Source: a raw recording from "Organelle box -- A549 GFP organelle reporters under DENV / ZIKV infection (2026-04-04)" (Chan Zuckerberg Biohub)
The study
Live A549 human lung adenocarcinoma cells, each well carrying one GFP-tagged organelle marker, were imaged in 3D on a spinning-disk confocal, uninfected or infected with Dengue or Zika virus. For this marker there is one well per condition; fields of one well may overlap and are not independent replicates.

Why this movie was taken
It is one of 8 Dengue fields in a systematic collection, not chosen for what it shows. Left: GFP-tagged NCLN, a marker for endoplasmic reticulum, as a maximum projection that may not span the whole cell depth (gamma 0.7, fixed contrast; the brightest parts can saturate). Right: label-free phase, one plane, reconstructed from brightfield. Five frames, at 0, 6, 12, 18 and 24 h after the first; filming began a few hours after virus was added, exact delay and dose not given. 0.352 µm per pixel. No channel reports which cells are infected, and virtual-stain channels are not shown. Cells can move, divide or detach unseen between frames. Bleaching, drift and focus are uncorrected.

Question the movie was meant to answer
Do the distribution or brightness of the endoplasmic reticulum marker, or the shape and number of cells, change over 24 h in a Dengue-exposed well, and how does this compare with the Zika and uninfected wells?

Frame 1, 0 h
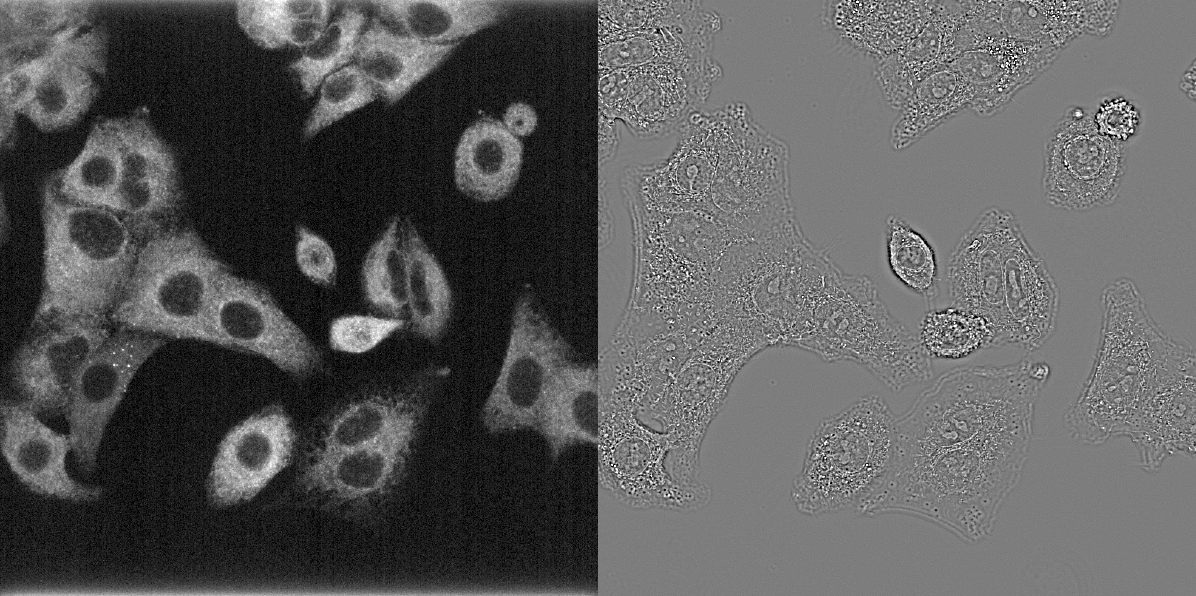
These A549 cells are epithelial, and their endoplasmic reticulum (ER) is continuous with the nuclear envelope, spreading through the cytoplasm as sheets and tubules. In other work, NCLN (nicalin) is an ER membrane protein that joins NOMO and TMEM147 in a complex at the translocon, helping ribosomes insert proteins with several membrane spans. Dengue relies on this organelle: its polyprotein is threaded through the ER membrane, and its RNA replicates in pockets of remodelled ER. The experiment asks whether that takeover visibly redistributes NCLN or harms the cells.

A few hours after virus was added, the ER looks largely ordinary. NCLN fills the cytoplasm and spares the nuclei, with a faint rim around some of them. In the broad cell with two nuclei, NCLN thins into a lacy network and fades before the cell edge seen in phase, so the flat margin holds little detectable ER. One cell in the left island carries bright NCLN puncta, of unknown cause.

Most cells are spread in islands with open space between them. A few compact cells are dense in phase, and one is especially NCLN-bright, probably because rounding stacks more ER in depth; they may be poorly attached, dividing or stressed. Nothing here identifies infected cells.

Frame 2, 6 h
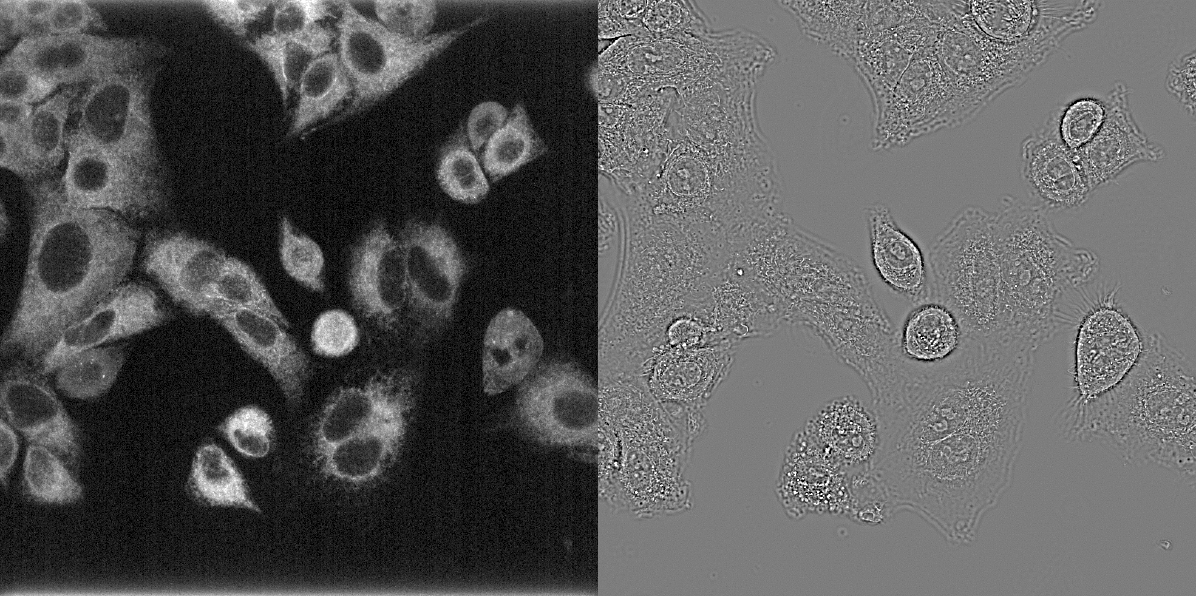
The population is still growing and remodelling, with no common ER change that would mark a Dengue takeover. The oval cell beside the broad binucleate cell has probably divided: two smaller NCLN-bright cells now occupy its place. The isolated cell with a compact partner has become a trio, probably by another division, though six unseen hours leave arrivals possible.

The NCLN-bright compact cell has become a sphere with no dark nucleus. Mitotic nuclear-envelope breakdown could do this, but so could ER projected over the nucleus of a detaching cell. Near the opposite edge, a flat cell has pulled in, left fine retraction fibres and lost its nuclear outline, while NCLN covers most of its body except small dark patches. This is probably mitosis, with condensed chromosomes keeping the ER out; a cell in an uninfected field of this collection took the same form, and two flat cells lay in its place six hours later. Stress is less likely.

The neighbouring elongated pair has flattened, and its ER thins outward like that of the binucleate cell, whose lacy ER persists. As at 0 h, each cell of the pair keeps more NCLN on the side of the nucleus away from its partner. Spreading alone could explain this. The punctate cell, if the same one, is rounder with fewer puncta, so they were not clearly a growing viral structure.

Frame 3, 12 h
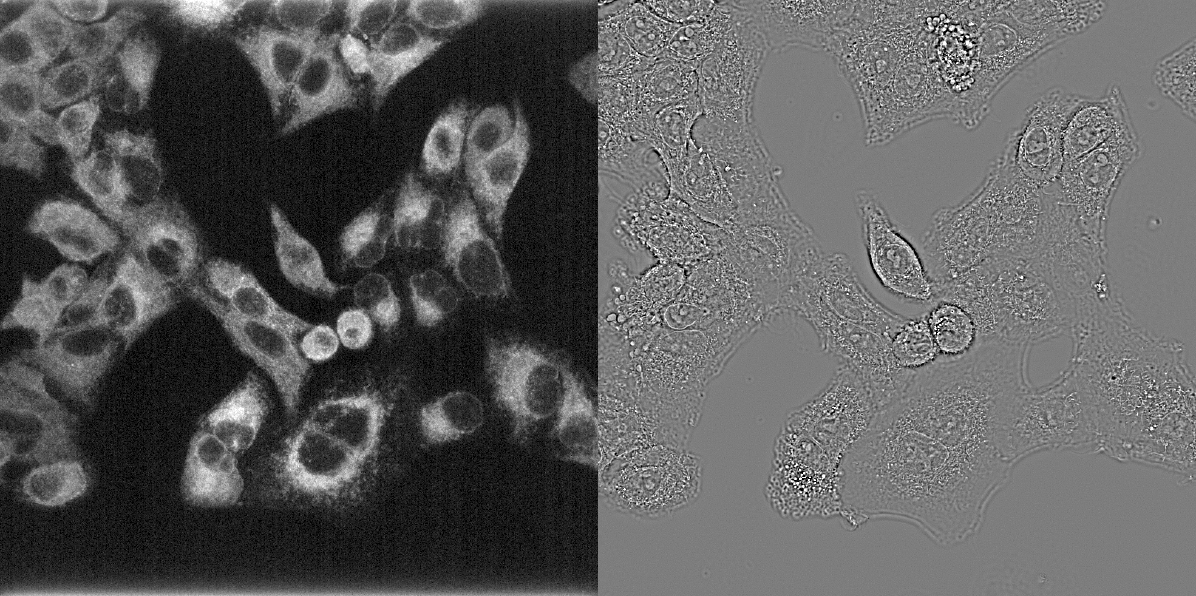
A strikingly one-sided ER appears now in a subset of cells, but spreading after division could produce it as well as Dengue. In the flat cells now bridging the gap between islands, NCLN is concentrated as a compact mass on one side of the nucleus, roughly three to ten times brighter than opposite, while a thin nuclear rim outlines the rest; several nuclei look lobed or fragmented. In other work, Zika and Dengue gather ER beside the nucleus into replication compartments (PMC10754076), so infection could contribute. Yet the elongated pair was already two- to threefold one-sided, and flat bridging cells in an uninfected field show the same mass, thin rim and lobed nuclei, at about four- to sixfold. No channel reports virus. The binucleate cell's NCLN has also brightened into a perinuclear collar, with lace still outside.

The sphere probably divided: two small, bright, rounded cells with dark nuclei now touch at its place, favouring mitosis over detachment. The contracted cell with retraction fibres is no longer recognisable; its daughters are probably among the new flat cells.

In the upper island, a compact NCLN-bright body matches a cluster of phase-dense blebs, probably a dying cell of unknown infection status. Other cells, including the spindle-shaped one, keep evenly spread ER.

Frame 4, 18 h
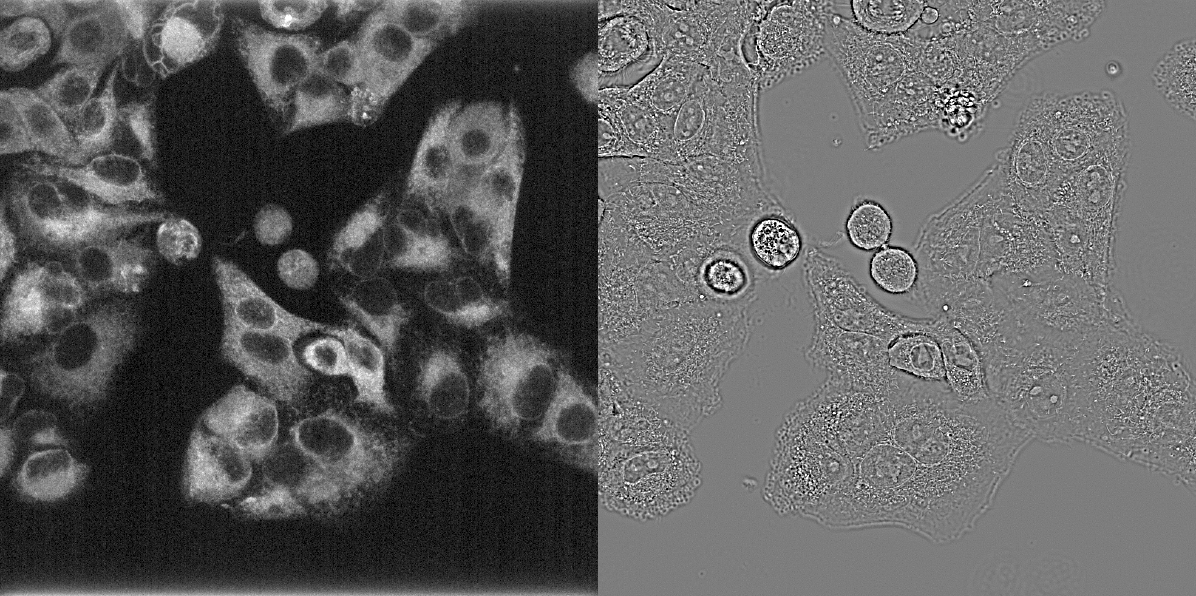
Division, ER remodelling and cell death are running side by side. The spindle-shaped cell has probably divided: two smooth spheres touch near its former place, each with a little under half of the NCLN it held, spread evenly and with no clear nucleus, as expected of late or just-finished mitosis. The earlier bright daughter pair has regained shape and is respreading, which supports a completed division.

The one-sided NCLN mass with a thin nuclear rim persists in the flat bridging cells, about five to seven times brighter on the heavy side. In the most isolated of them it has swung roughly a quarter turn around the nucleus, so its place is not fixed. Persistence alone does not point to virus: uninfected bridging cells also stay one-sided over six hours, though less strongly, at three- to fivefold. A cell at the upper edge of the left island has a dense mass beside a web of curved rims, perhaps lobes of an abnormal nucleus or ER-lined vacuoles. The binucleate cell's collar has opened out on one side, so that change was not progressive.

The dying body's NCLN is now broken into spots among phase-dense blebs. Two granular spheres beside the left island, with patchy NCLN, are probably dying too, though mitosis is not excluded; infection remains unproven.

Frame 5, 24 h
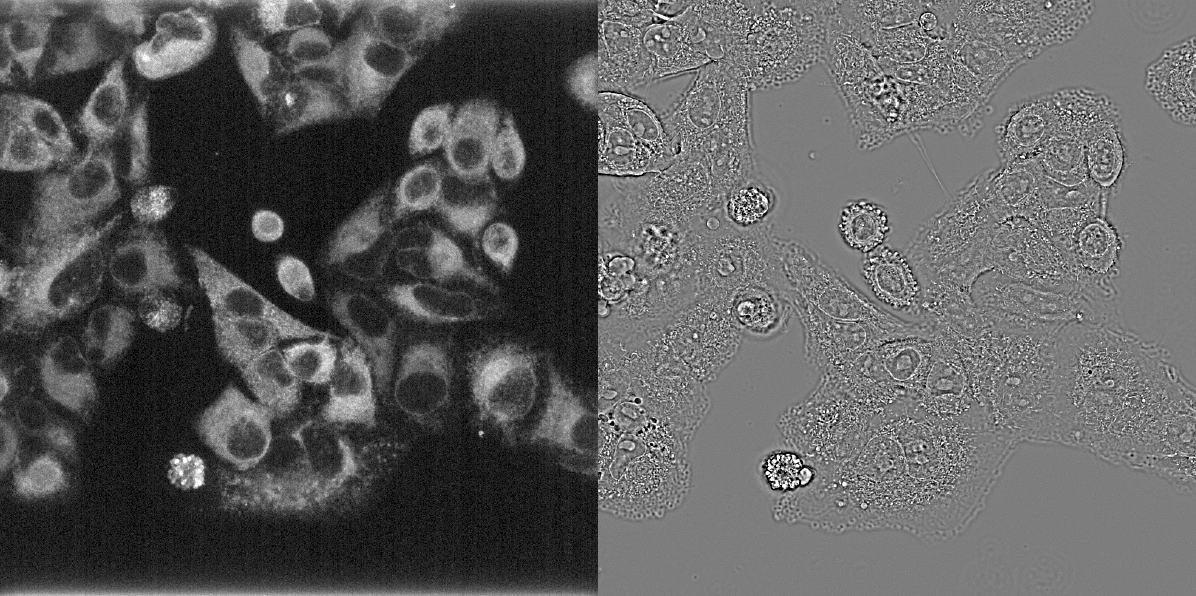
Cell injury is now more prominent than growth, although most cells remain attached with recognisable nuclei and ER. The granular pair beside the left island stays rounded and blebbed, favouring death over mitosis, and two further clusters of swollen vesicles in that island are probably more dying cells. One of the two cells beside the binucleate cell has probably died: a blebbed body full of bright NCLN globules lies near its former place. In the upper island, vesicles around one bright NCLN core now fill a dark gap in a neighbour's ER; epithelial cells can engulf dying neighbours (PMC5712531), so this may be clearance, though it could be a different body.

The two smooth spheres have blebbed surfaces and have not respread, but phase now shows a nucleus-like outline in each. Re-formed nuclei support my division reading. Blebs also occur during cytokinesis and spreading (PMC6391022), so slow recovery and injury both remain possible.

The binucleate cell's collar is now broken and its outer ER spotty, suggesting ER stress or thinning. In the right island, several cells have become compact, one pair joined by a thin strand, perhaps through retraction or division. One-sided NCLN has eased to about three- to fourfold in bridging cells. Late Dengue damage fits the injury: blebbed bodies are much rarer in three uninfected fields, but crowding or imaging stress could contribute.

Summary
The ER, continuous with the nuclear envelope, is where Dengue makes its proteins and copies its RNA; GFP-NCLN marks this membrane here. At 0 h, NCLN filled most cytoplasm evenly and spared the nuclei, though one elongated pair already held it more on one side. By 6 h, cells were probably dividing: two had replaced the oval cell, a flat cell had rounded with chromosome-like gaps in its ER, and a compact cell had become a sphere, replaced at 12 h by a touching pair that was respreading at 18 h. From 12 h, flat cells closed the gap between islands, and several held NCLN as a one-sided mass with a thin rim around the nucleus. The asymmetry was strongest at 12 and 18 h and had eased by 24 h, while other cells kept even ER. A dying cell appeared at 12 h, with NCLN in spots by 18 h. By 24 h roughly six blebbed or vesicle-filled bodies were present. Two spheres, probably daughters, stayed unspread but showed nucleus-like outlines. Most cells stayed attached, so injury involved a subset.

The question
This movie answers partly; the comparison adds one other Dengue, one Zika and three uninfected fields. NCLN distribution changed in a subset, but one-sided masses with thin rims and lobed nuclei also occur in uninfected bridging cells. In a few hand-picked cells from one uninfected field, the asymmetry was 3.6- to 6.1-fold at 12 h and 1.7- to 3.2-fold at 24 h, against 3.1- to 10-fold and 3.0- to 4.2-fold here. Dengue may strengthen it, but it is not a signature of infection. Mean NCLN brightness fell only about 7% over 24 h here, within the 6 to 21% falls across all fields, so it shows no virus effect. Cell shape and growth differ more. NCLN-covered area rose here from 36 to 45% at 18 h, then fell to 42%; the other Dengue and the Zika field also dropped after 18 h (51 to 46%, 48 to 44%), whereas all three uninfected fields kept rising (to 62, 56 and 80%). Blebbed bodies at 24 h were about six here, similar in the other Dengue field and more numerous in the Zika field, but none to two in each uninfected field. Cell number probably rose early, but migration and unseen deaths prevent a reliable count. This fits virus-associated injury and stalled growth, but infection is unmarked and there is one well per condition, so well effects cannot be excluded.

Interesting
1. Several cells with one-sided NCLN also have lobed or multiple nuclear outlines (12 and 18 h), and so do uninfected bridging cells. Spreading after division may shape both, with infection perhaps adding to it. The association is moderately clear, the cause uncertain. A DNA stain, double-stranded RNA staining and 10-minute imaging in infected and uninfected wells would separate these.

2. The two smooth spheres at 18 h together held most of the spindle-shaped cell's NCLN, and at 24 h each had a nucleus-like outline but was blebbed and unspread, whereas the earlier daughter pair respread. Division with delayed spreading is probable; early death is possible, with low confidence. A histone reporter with a caspase sensor, in infected and uninfected wells, would test it.

3. NCLN in dying cells became spots or globules (18 and 24 h). The ER may fragment into vesicles, or membrane may merely fold into blebs. I am fairly sure of the pattern, not the mechanism. A luminal ER marker with photobleaching would test continuity, and a membrane dye would distinguish blebs.

